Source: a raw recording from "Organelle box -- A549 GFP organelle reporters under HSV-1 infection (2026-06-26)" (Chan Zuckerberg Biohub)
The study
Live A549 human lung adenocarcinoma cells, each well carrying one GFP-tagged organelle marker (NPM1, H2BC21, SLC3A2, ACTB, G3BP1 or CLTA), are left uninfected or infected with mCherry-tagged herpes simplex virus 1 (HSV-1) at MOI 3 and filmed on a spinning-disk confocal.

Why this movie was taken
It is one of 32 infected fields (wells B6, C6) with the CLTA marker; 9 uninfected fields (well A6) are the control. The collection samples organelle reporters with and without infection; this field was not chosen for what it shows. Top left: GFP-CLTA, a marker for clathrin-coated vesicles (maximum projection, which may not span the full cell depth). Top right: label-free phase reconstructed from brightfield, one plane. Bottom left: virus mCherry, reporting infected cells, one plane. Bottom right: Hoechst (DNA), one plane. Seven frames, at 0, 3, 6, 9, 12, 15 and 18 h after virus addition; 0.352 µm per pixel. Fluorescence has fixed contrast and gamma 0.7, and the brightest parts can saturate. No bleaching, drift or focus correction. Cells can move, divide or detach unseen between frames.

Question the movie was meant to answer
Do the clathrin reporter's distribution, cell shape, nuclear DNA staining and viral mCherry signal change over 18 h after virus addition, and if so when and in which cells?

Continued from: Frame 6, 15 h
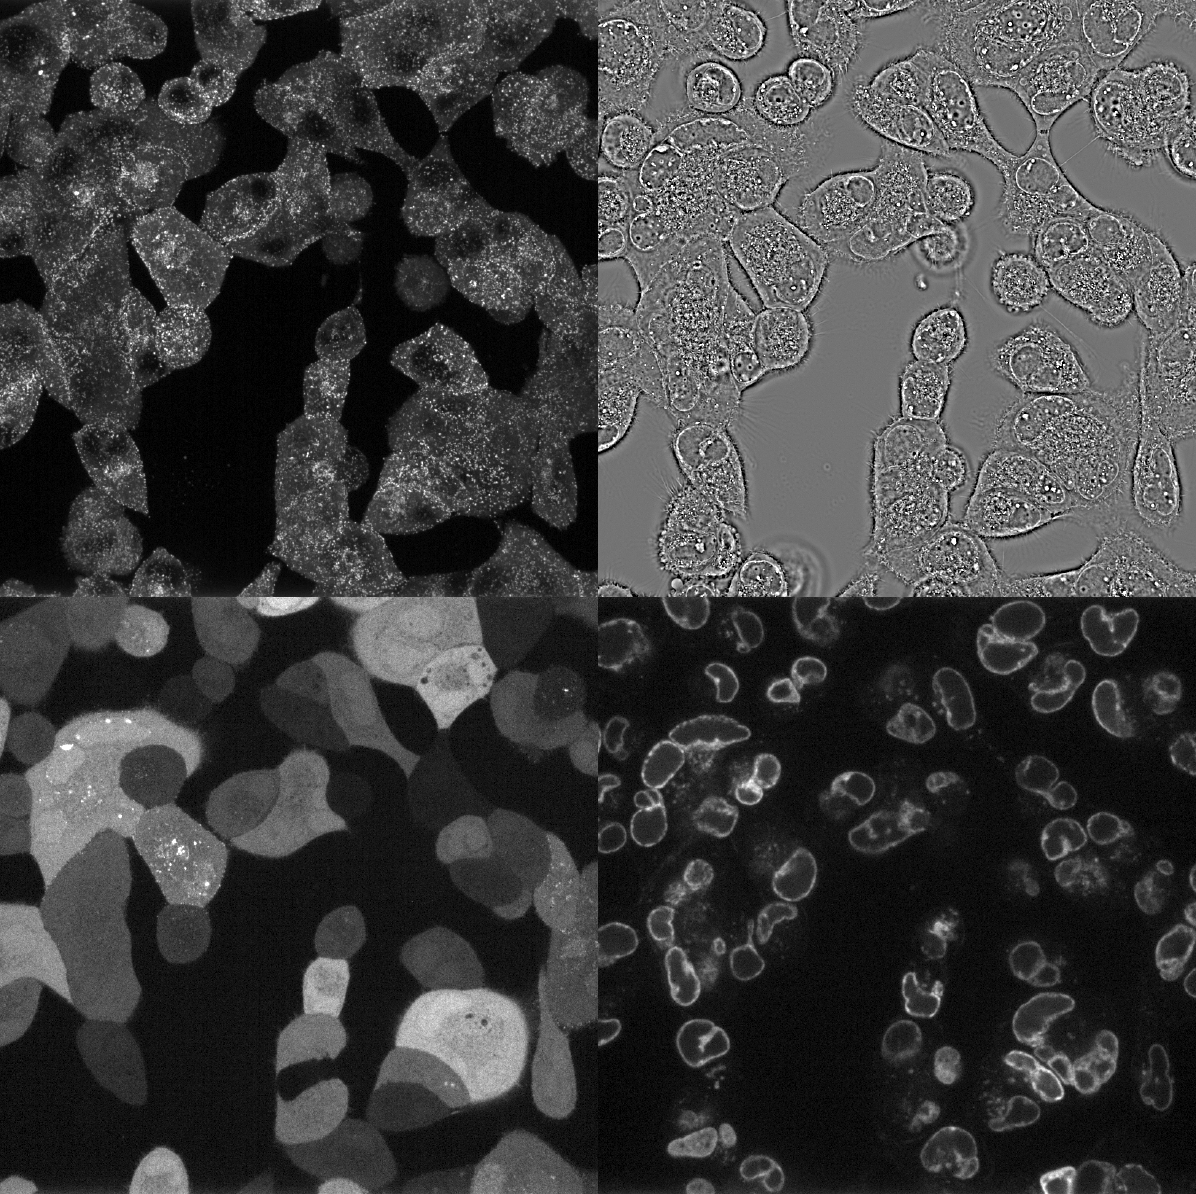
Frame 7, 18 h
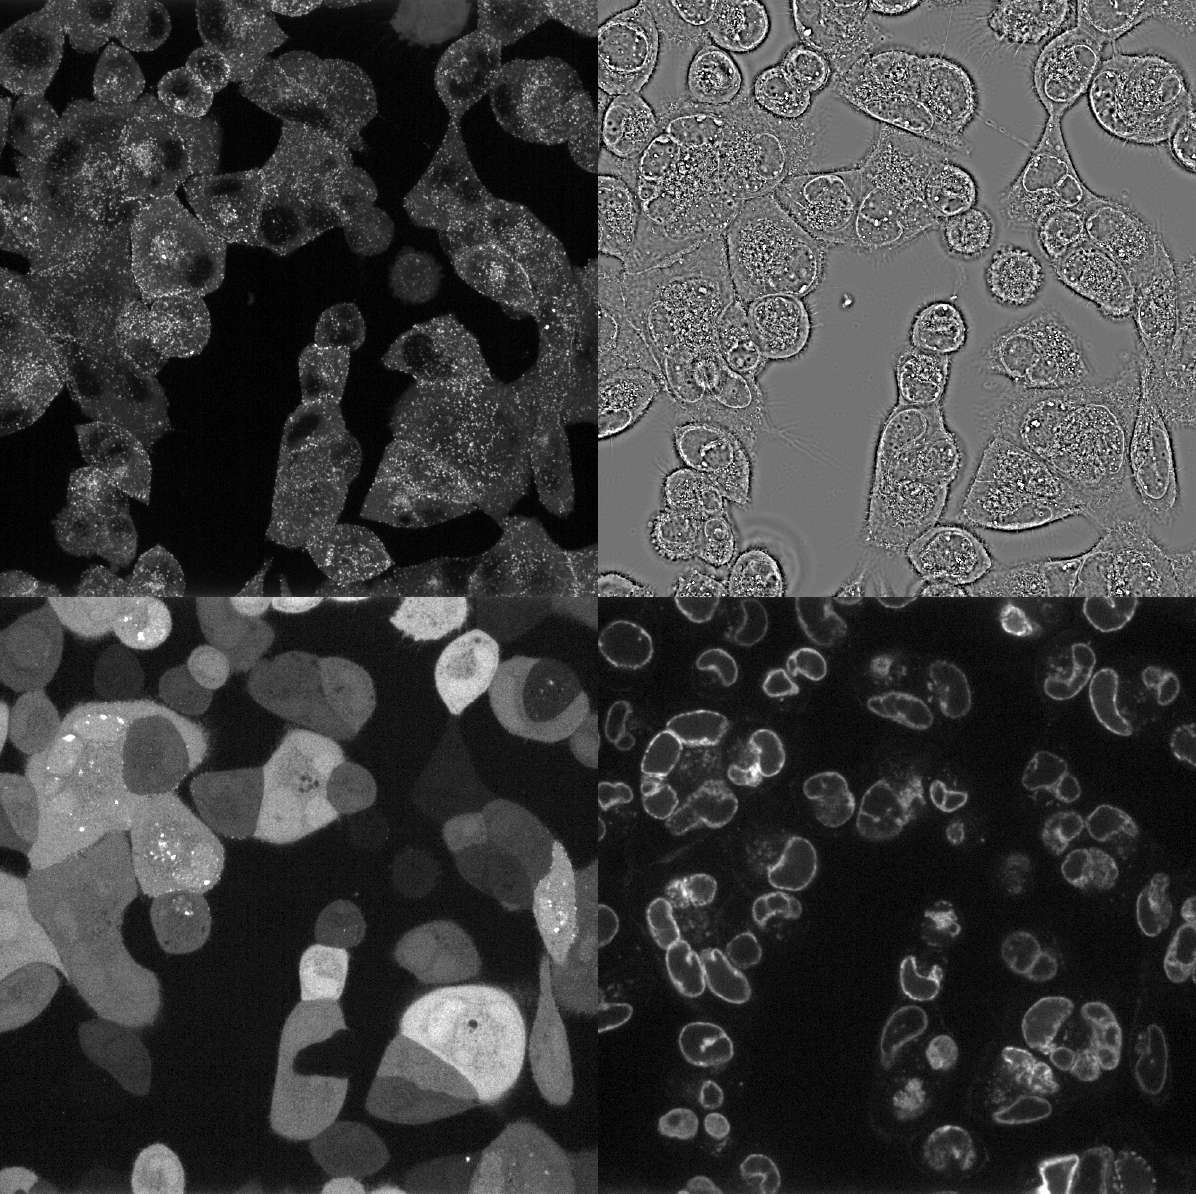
HSV-1-infected cells are now in late infection, and at least one strongly positive cell seems to be failing. The broad cell at the top edge has pulled in from its neighbours and rounded, with a spiky border. Its clathrin puncta have given way to an even signal without resolved spots, and the ring-shaped nuclei of 15 h have been replaced by one small, strongly Hoechst-stained mass. Collapsing adhesion, trafficking and chromatin, perhaps early death, would explain this, though rounding beyond the imaged depth could also hide puncta. Nearby, a tapering cell has withdrawn its tail, leaving a thin retraction fibre.

Foci of viral product appear in more cells, including the small round one below the oval cell, and are much brighter in one at the right edge. The crescent-shaped cell holds about as many as at 15 h, so foci have stopped accumulating there while they build up elsewhere.

Many nuclei remain Hoechst-rimmed rings, but a few show coarse clumps. Elsewhere clathrin puncta persist, mostly scattered, and one moderately positive cell has spread; open gaps stay near a third of the field, so net retraction has stalled since 12 h. A few cells stay almost mCherry-dark, so the sheet finishes as unevenly as it began.

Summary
HSV-1 turns these A549 cells from a clathrin-sorting epithelial sheet into retracted cells carrying virus-remodelled nuclei. At 0 h clathrin occupies scattered puncta and juxtanuclear clusters, probably coated pits and trans-Golgi or endosomal membranes. Neighbours begin separating by 3 h, before viral mCherry is detectable. At 6 h a minority express viral product and the first nuclei look hollow. By 9 h expression is stronger and more widespread, many nuclei hold DNA-poor voids, gaps cover a quarter of the field, the first small viral foci appear and fewer compact clathrin clusters remain. By 12 h most cells are positive, and many nuclei have become Hoechst rims, as expected if replication compartments expand and push host chromatin outward (PMC6832731). Several clathrin clusters have plainly loosened into scattered puncta, perhaps because Golgi membranes disperse. At 15 h foci gather in the cytoplasm of a few cells. At 18 h one strongly positive cell rounds, loses its resolved puncta and condenses its DNA, possibly failing. Other cells spread or re-contact neighbours, and net retraction stalls after 12 h.

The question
Largely answered. Viral mCherry is absent at 0–3 h, faint in a minority at 6 h, stronger through 9–12 h, in most cells from 12 h and in nearly all by 18 h, at very unequal levels. DNA moves to the nuclear rim from 6 h and widely by 9–15 h, including in at least one mCherry-dark cell. Cell shape changes from 3 h, in positive and dark cells alike; gaps grow from none to about a third of the field by 12 h. Compact clathrin clusters become fewer by 9 h and clearly loosen from 12 h, yet puncta persist in most cells at 18 h. Three uninfected fields do the opposite: they begin with gaps and close them, their nuclei stay filled, and their compact clathrin clusters persist. Two other infected fields, one from a second well, repeat the whole sequence. Infection is therefore the likely cause of retraction, margination and loss of clathrin clusters by 9–12 h. The slight loosening at 3 h is too small to attribute. The controls come from one well and start sparser, so density or well effects are not excluded, and rounding and focus still limit the clathrin reading.

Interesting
1. Some of the earliest positive areas, including the crescent-shaped cell, are large and appear to hold several nuclei. Large cells may capture more virions, or cells may have fused. Binucleate cells also occur in uninfected fields, and sharp mCherry steps between touching cells argue against widespread fusion. Cell boundaries are uncertain, so confidence is low to moderate. A membrane label with frequent imaging, plus mixing two differently labelled populations, would separate fusion from pre-existing multinucleation.

2. Chromatin margination can precede detectable mCherry: at 9 h a void-filled nucleus lies in a dark notch beside a positive cell, and that cell turns positive by 12 h. The reporter may be expressed late, or mature slowly. Confidence is moderate, because overlap could confuse assignment. ICP4 or ICP8 staining, with and without a polymerase inhibitor, would test this.

3. Viral foci do not track total expression. The oval cell has many at moderate brightness, while the very bright broad cell beside the notch shows no comparable foci at 18 h. Cells may differ in assembly efficiency or aggregation. I am confident in the contrast, not its cause; TGN46 and glycoprotein staining with correlative electron microscopy could distinguish them.

